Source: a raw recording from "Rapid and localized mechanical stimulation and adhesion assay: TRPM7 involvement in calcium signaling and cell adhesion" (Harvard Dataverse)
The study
The authors vibrate the soft gel beside human umbilical vein endothelial cells (HUVECs) with a glass probe and image intracellular calcium. One series varies gel coating; the other compares siRNA against the ion channel TRPM7 with non-targeting siRNA.

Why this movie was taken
It is one of many single-field recordings collected to compare conditions, here the non-targeting siRNA control (siRNA 2 days earlier), on fibronectin-coated 20 kPa polyacrylamide at 37 C. Left: DIC. Right: same field, YPet/ECFP ratio of the Cameleon sensor (higher = more calcium), log colours: blue <=1.5, cyan 2.0, green 2.7, yellow 3.7, red >=5. Brightness follows sensor fluorescence; colour in dim areas is unreliable. 40x widefield, about 0.4 µm per pixel (inferred). 39 unevenly spaced frames, 0-908 s: about 30 s apart at baseline, about 6-10 s for most intervals soon after each stimulus, then 30 s. Stimuli are logged between frames 7 and 8 (180-303 s) and between 25 and 26 (592-658 s). Imaging was paused while the probe was set about 6 µm from the cell edge, vibrated briefly (about 207 Hz) and lifted; vibration is not filmed and probe position is not logged. Fluorescence was smoothed and background-subtracted per frame; no bleach or drift correction.

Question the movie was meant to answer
Does the calcium ratio change after each stimulus and, if so, where, how much and for how long?

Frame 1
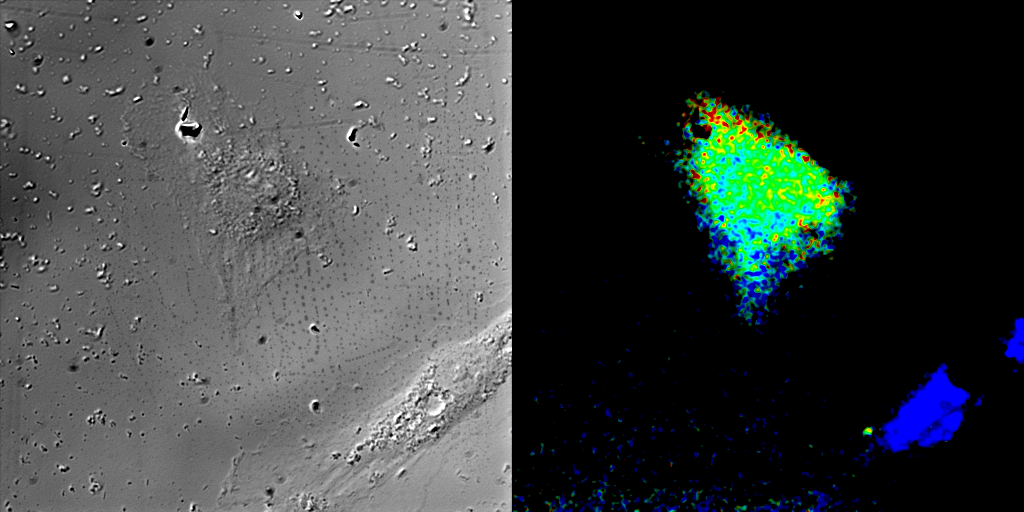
A single, well-spread endothelial cell sits at what looks like calcium rest, gripping fibronectin on the gel through integrins that tie the matrix to its actin cytoskeleton. DIC shows its granule-rich centre around the nucleus, thinning into flat lamella and a tapering, fibrous-looking extension. Endothelial cells generally keep cytosolic calcium near 100 nM by pumping it out across the plasma membrane and into the ER. Force can raise it by opening membrane channels or by triggering release from the ER. In Cameleon, calcium-bound calmodulin wraps its partner peptide and increases energy transfer from ECFP to YPet, so the ratio rises. Gel vibration will test that force pathway; non-targeting siRNA should leave TRPM7 in place.

The thick cell body, where the sensor is brightest, reads about 2 to 2.7 with fine mottling and no coherent hot spot or wave front, though one frame cannot show that this is steady. The extreme high and low values at the thin margins, and the low values in the extension, probably reflect weak signal rather than local calcium differences. The elongated neighbour reads uniformly at or below 1.5 over only part of its body; it probably expresses little working sensor and is fluorescing on its own, so its low ratio is not evidence of lower calcium.

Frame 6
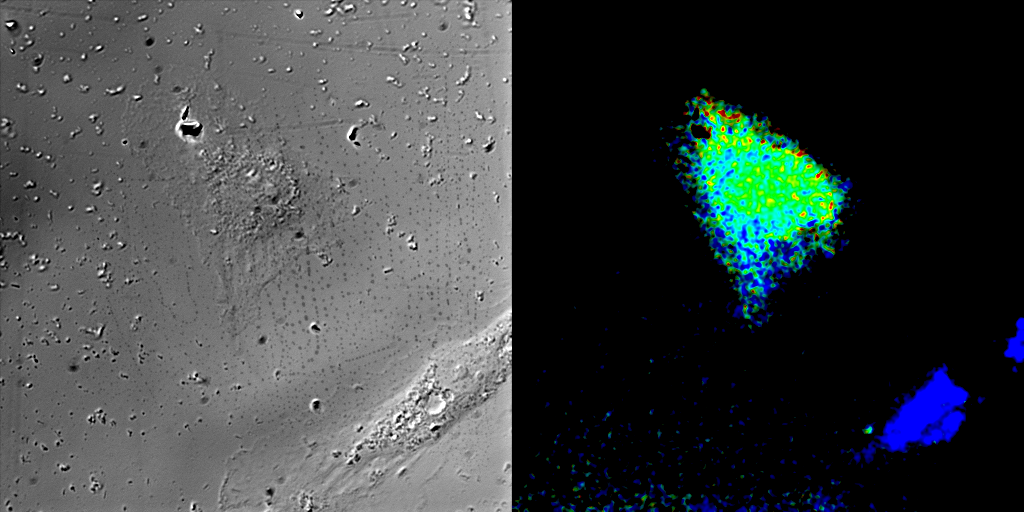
The cell shows a small, spontaneous rise and fall in its calcium ratio before any stimulus. The sensor-rich body climbs from about 2.5 to 2.7 at 48-72 s, roughly 8%, and drops to 2.4 by 96-119 s, slightly below where it began. No sharp spike or moving front crosses the body, and the frames are too far apart to time an onset.

The rise is graded: largest along the dim margin beside the dark particle (about 20%), weaker across the thick body and nearly absent in the extension. An even background error should also have moved the equally dim extension, so a weak calcium elevation, entering or released on the particle side and then pumped away, is the likelier reading. Endothelial cells can fluctuate like this, although an uneven background could still mimic the gradient. A response to gel vibration will need to exceed this 8% swing in the well-labelled body.

DIC shows no retraction, so adhesions and contractile tension seem stable; only the thin edges of the cell and its neighbour shift slightly. The neighbour stays at the bottom of the ratio scale, where no change could be seen.

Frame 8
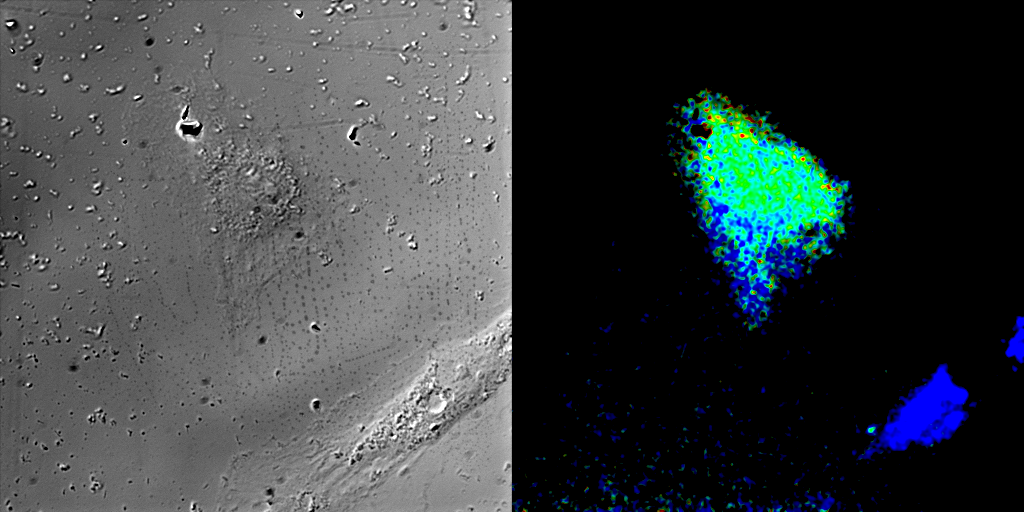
The cell has very probably received its first gel vibration in this interval, yet its calcium is not raised now. The frame labelled 143 s matches the last one before the pause, logged at 180 s, and the present frame the first after it, logged at 303 s, so the even labels understate the gap. Particles on the gel just beyond the tip of the extension have been swept away during the pause, which suggests that the probe worked there, between this cell and its neighbour.

Across the pause the sensor-rich body falls by about 5%, from 2.3 to 2.2, with no wave or hot spot, and the extension nearest the presumed probe site falls too. In three sister control cells, imaging resumed with the ratio already 10-22% up and still high a minute later, so a transient cleared unseen would have to be unusually brief here. More likely the force opened too few channels. The fall could be calcium still settling from the earlier rise; the sensor is also slightly brighter, so refocusing could contribute.

The cell keeps its outline, with no obvious detachment or contraction. The neighbour's margin facing the disturbed gel, smooth before, now carries small ridges, as a ruffling edge would.

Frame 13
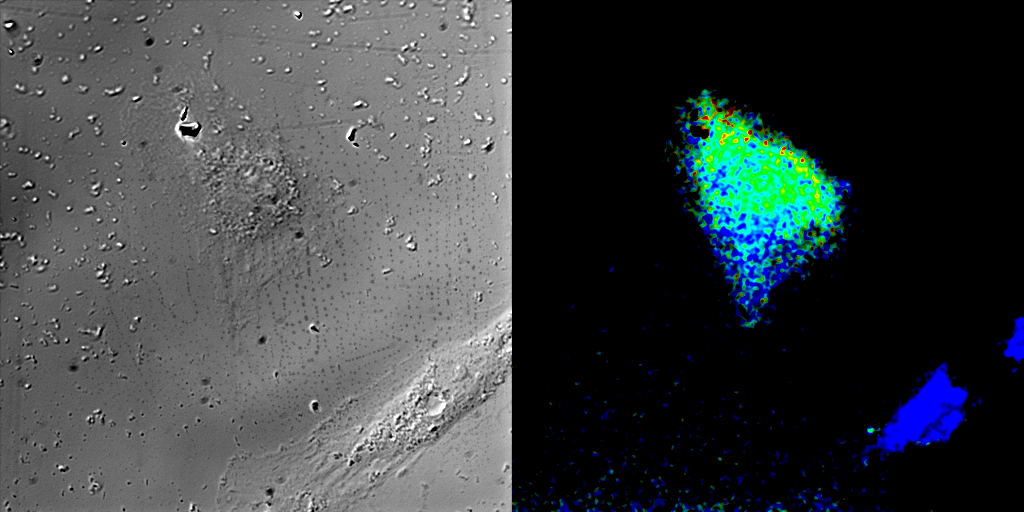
The cell shows no calcium rise after the first vibration, and no decaying tail of an earlier one. At 6-10 s spacing, these frames cover about 38 s after imaging resumed, rather than the 120 s the labels imply. The sensor-rich body stays level at about 2.2, varying by only a few percent, and remains below every pre-stimulus frame. The drop across the pause has therefore lasted instead of recovering, as expected if the cell is settling to a lower resting level or if the optics shifted.

High flecks gather along the margin running from the dark particle, away from the extension, in the last frame. No front spreads inward, so a small background or channel-alignment error is likelier than local influx.

The sister control cells were at or near their peak in this window, so a normal-sized response should be visible. Retaining TRPM7 evidently does not guarantee one. Meanwhile the end of the extension carries small, shifting bumps along its edge, and the neighbour's facing margin sharpens into a ridge. Both look like actin-driven edge ruffling rather than retraction, so adhesion is not obviously lost.

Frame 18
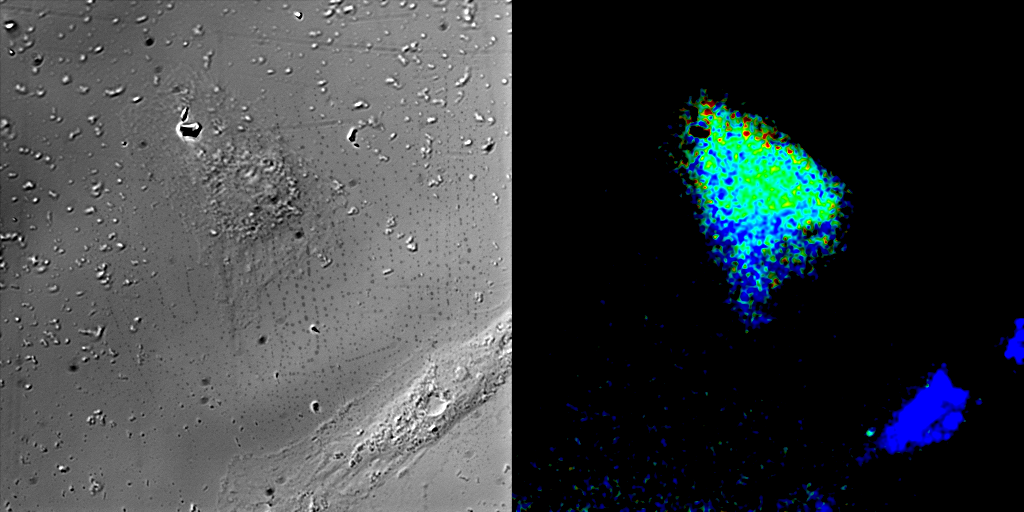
The cell shows no late or oscillating calcium response. Repeated ER release, which can make stimulated endothelial cells oscillate, would appear as body-wide rises and falls. Instead, the sensor-rich body eases from about 2.2 to 2.1, continuing the slow decline that began before the pause.

The high flecks along the margin keep changing position without spreading inward, while the extension stays low. Channels opening locally could produce brief spots, but calcium should then diffuse into the adjacent cytosol; weak sensor signal with a background or alignment error fits better.

By now about 100 s have passed since imaging resumed. A slow, sustained store-operated entry phase is therefore not evident, and a transient confined to the pause would have been shorter than those seen in sister control cells. The granular centre is unchanged and nothing retracts. At the tip of the extension a thin edge persists as a fine ridge, so this end of the cell remains an active margin without a measurable calcium rise.

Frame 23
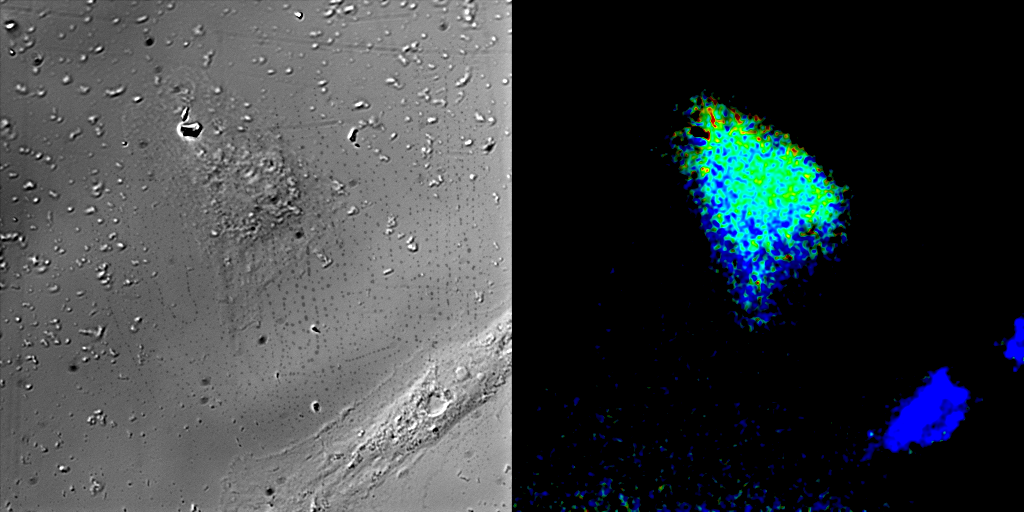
The cell keeps its cytosolic calcium low, with entry, release and removal close to balance. The sensor-rich body reads about 2.1 to 2.2, slightly higher at 454-478 s and then 2.1, well below its level at the start of the movie. A cluster of high flecks near the side lobe at 478 s is gone by the next frame and never spreads, so weak-signal noise is likelier than a channel opening or an ER puff.

With sampling now slowed to about 30 s, this frame lies nearly four minutes after imaging resumed. That makes a delayed or sustained influx from the first vibration unlikely, although a brief spike could fall between frames. The neighbour's ratio sits at the bottom of the scale and could not show a change.

The extension is not still: its tapered tip has become blunt and broader, with a ruffled front, as a small lamellipodium pushed out by actin assembly would look. The neighbour's facing margin also carries a continuous ridge. Such edge activity is common in spreading endothelial cells and cannot be tied to the vibration. This stretch serves as a second, lower baseline for the next stimulus.

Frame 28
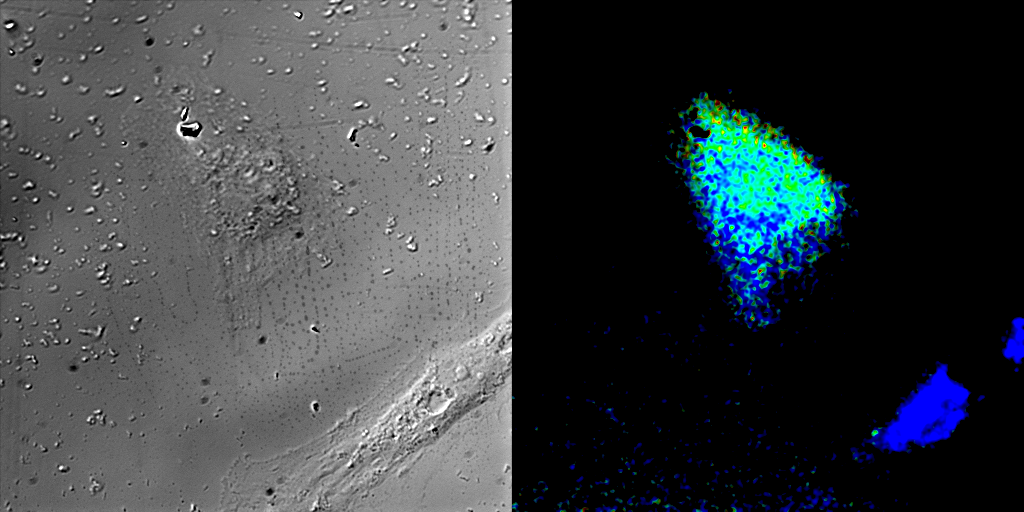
The cell has probably now received its second vibration, between the frames labelled 573 and 597 s (logged 592 and 658 s), and again its calcium is not raised when imaging resumes. Small particles on the gel beyond the extension have moved again, so the probe probably returned to about the same place. The sensor-rich body reads about 2.1 before the pause and in the first frame after it, then 2.0 by 621-645 s. The part nearest the extension is about 4% higher in the first frame but not 7 s later, which is too small and brief to separate from noise. No wave, hot spot or decaying tail appears.

The current frame is about 14 s after imaging resumed. The pause was about half as long as the first, and a sister control cell stimulated across an equally long pause was still climbing when filming restarted. A response of that kind is absent here, although a briefer transient remains possible.

The roughly 3% dip in the body is close to frame-to-frame noise, so it is not evidence of calcium falling below rest. The cell does not contract or retract, and the tip of its extension stays broad and ruffled.

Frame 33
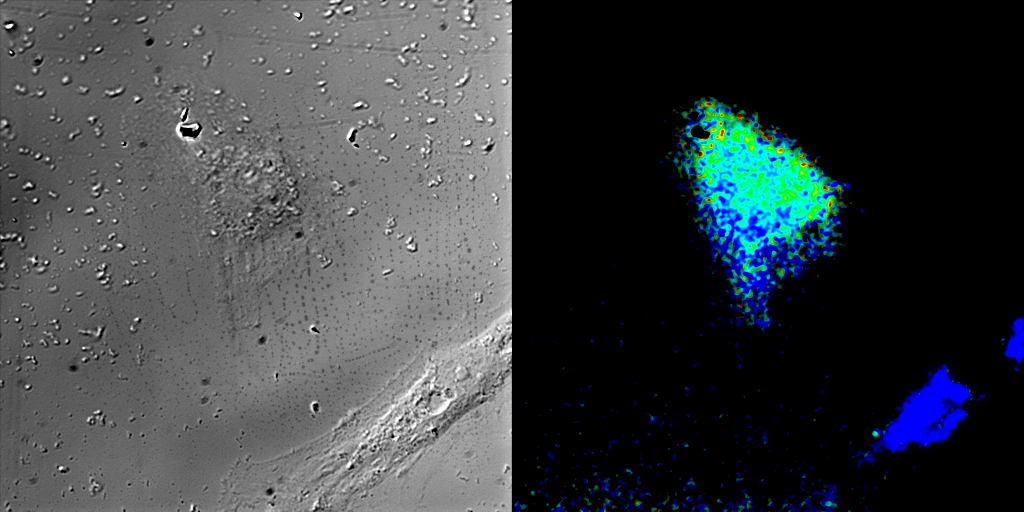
The cell stays at its low resting ratio after the second vibration, with neither a delayed wave nor a decaying tail. The sensor-rich body reads about 2.0 to 2.1 throughout, back to its level just before the pause and within frame-to-frame noise of it. The long decline seen earlier has flattened, so entry and removal of calcium now appear balanced at this level.

High flecks beside the dark particle and along the adjoining margin reshuffle between frames without feeding calcium into the body, so they still look like weak-signal noise rather than channel openings.

The current frame lies about 70 s after imaging resumed. Sustained influx or store-operated entry following ER release would probably show by now; a brief transient during the pause cannot be excluded. The granular centre and extension give no sign of contraction or injury, and the extension's squared front keeps ruffling. The tip can therefore remodel its edge while cytosolic calcium, as far as this sensor shows, stays flat.

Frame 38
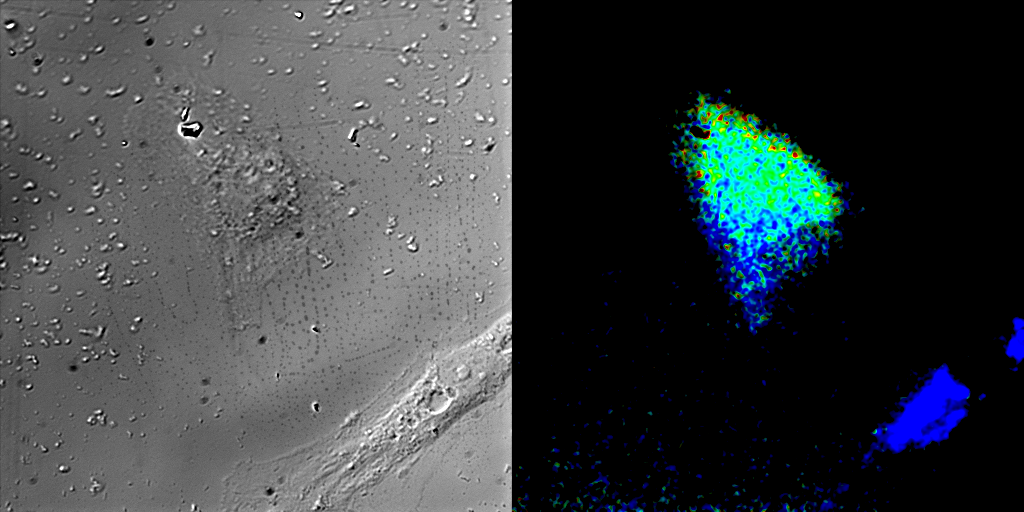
The cell remains near calcium rest almost four minutes after the second vibration, with sampling again about 30 s and no delayed or sustained rise. The sensor-rich body reads about 2.05 to 2.1, slightly higher at 812-836 s, lower at 860 s and higher again at 884 s. These steps of about 2% match frame-to-frame noise and are far smaller than the 8% swing before any stimulus, so they do not qualify as late store-operated entry or an oscillation. DIC focus also softens here, and 30 s sampling could miss a brief spike.

High flecks along the thin margin again change position from frame to frame. The granular centre and extension persist, and the extension's front still carries a ruffle.

After both stimuli, then, this control cell shows no calcium response that outlasted the pauses. Sister control cells stayed raised for two minutes or more, which makes a complete response hidden in both pauses unlikely. Perhaps too little force reached its adhesions and channels through the thin extension, or the cell was insensitive. Neither possibility tests TRPM7's role, because this cell should still carry the channel.

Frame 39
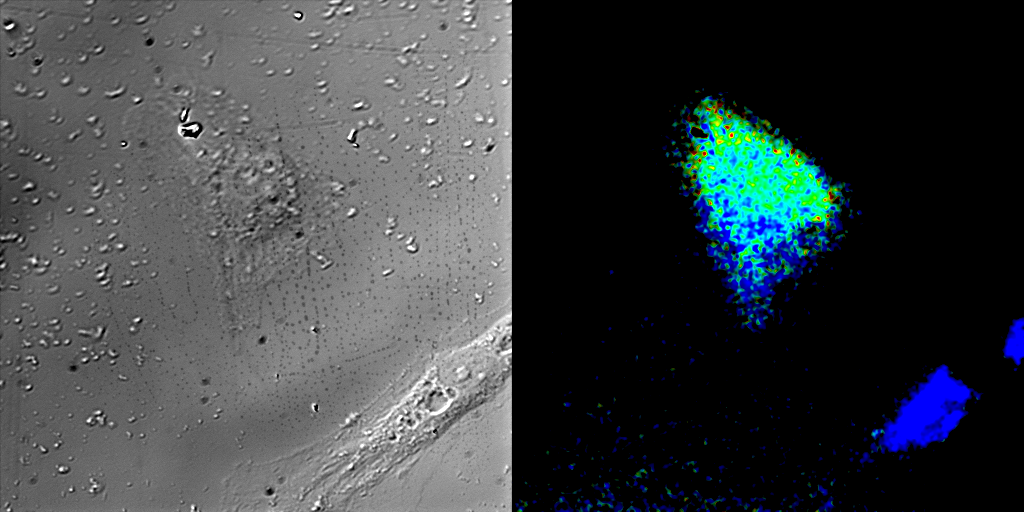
The cell ends the recording near calcium rest, about 250 s after imaging resumed from the second pause. The sensor-rich body reads about 2.1, the same as at 884 s, so the small upturn neither builds nor reverses, which fits noise rather than late store-operated entry. High flecks along the thin margins rearrange again without spreading inward, and the granular centre persists although DIC focus has softened.

So neither stimulus is followed by a ratio rise. Earlier work with this kind of assay counted changes within 10% as no response, and its untreated cells all responded, 80% across the whole cell and 20% locally [PMC3203865]. Three sister non-targeting cells also rose by about 23-34%. This cell is therefore an exception rather than a typical control. That work found that full responses need calcium entry, ER release, intact F-actin and myosin contractility; weak coupling at any of these steps, or too little force, could explain the silence. Nothing here shows that its own sensor could report a large rise. TRPM7's contribution can be judged only across many cells.

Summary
Endothelial cells keep resting cytosolic calcium low by balancing entry and ER leak against removal by plasma-membrane and ER pumps. Force can shift this balance by opening channels or triggering ER release, and Cameleon reports such shifts as a changed FRET ratio. Before any stimulus this fibronectin-bound cell rose slightly, its body going from about 2.5 to 2.7 at 48-72 s and back to 2.3-2.4. It read about 2.2 when imaging resumed after the first vibration (label 167 s, logged 303 s), settled to 2.1, and stayed at 2.0-2.1 after the second (label 597 s, logged 658 s). No wave, local rise, oscillation or decaying tail appeared during nearly five minutes of imaging after the first or about 250 s after the second.

The body's ratio fell by about 17% overall, nearly all of it in the first ten minutes, then levelled off. The granular centre persisted without retraction or injury. The tip of the extension broadened from tapered to blunt and ruffled, and the neighbour's facing margin became ridged.

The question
The answer for this cell is no detectable response. The key comparisons are labels 143 with 167 s, and 573 with 597-645 s: the body changed by about -5% and by 0 to -3%, and no third of the cell rose by more than 5%. Earlier work with this kind of assay counted changes within 10% as no response [PMC3203865]. The stimulus was probably delivered, because particles on the gel beyond the extension moved during both pauses. Imaging stopped for about 123 s and 66 s, so a brief transient could have been missed. However, three sister control cells, after pauses of 66-246 s, resumed imaging with the ratio 10-22% up, peaked 23-34% up and took two minutes or more to recover, so a response like theirs would have been seen. An insensitive sensor in this cell is not excluded. One control cell cannot show what TRPM7 does.

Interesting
First, the small rise at 48-72 s is strongest on the particle side, about 8% in the body and absent in the extension. It and the fall that follows may be a spontaneous calcium transient, or calcium raised by handling, being cleared. Bleaching during imaging explains the fall less well: the ratio dropped across the first, unexposed pause and stayed level through the last 14 exposures. Focus or uneven background remain possible. Separate channel traces and unstimulated cells would distinguish these.

Second, the cell failed to respond where sister cells did. The presumed probe site lies beyond its thin extension, so force may have been poorly passed to the body; the earlier work found that responses need F-actin and myosin contractility [PMC3203865]. Placing the probe beside the thick body, then adding ionomycin to test the sensor, would separate weak coupling from a poor reporter.

Third, the extension's tip and the neighbour's margin remodel near the disturbed gel. The edge changes are visible, but shifts of the tip edges began before stimulation, so a mechanical cause is only a guess; unstimulated and sham-probed cells would test it. The neighbour's ratio sits at the bottom of the display scale throughout, so its calcium cannot be read.

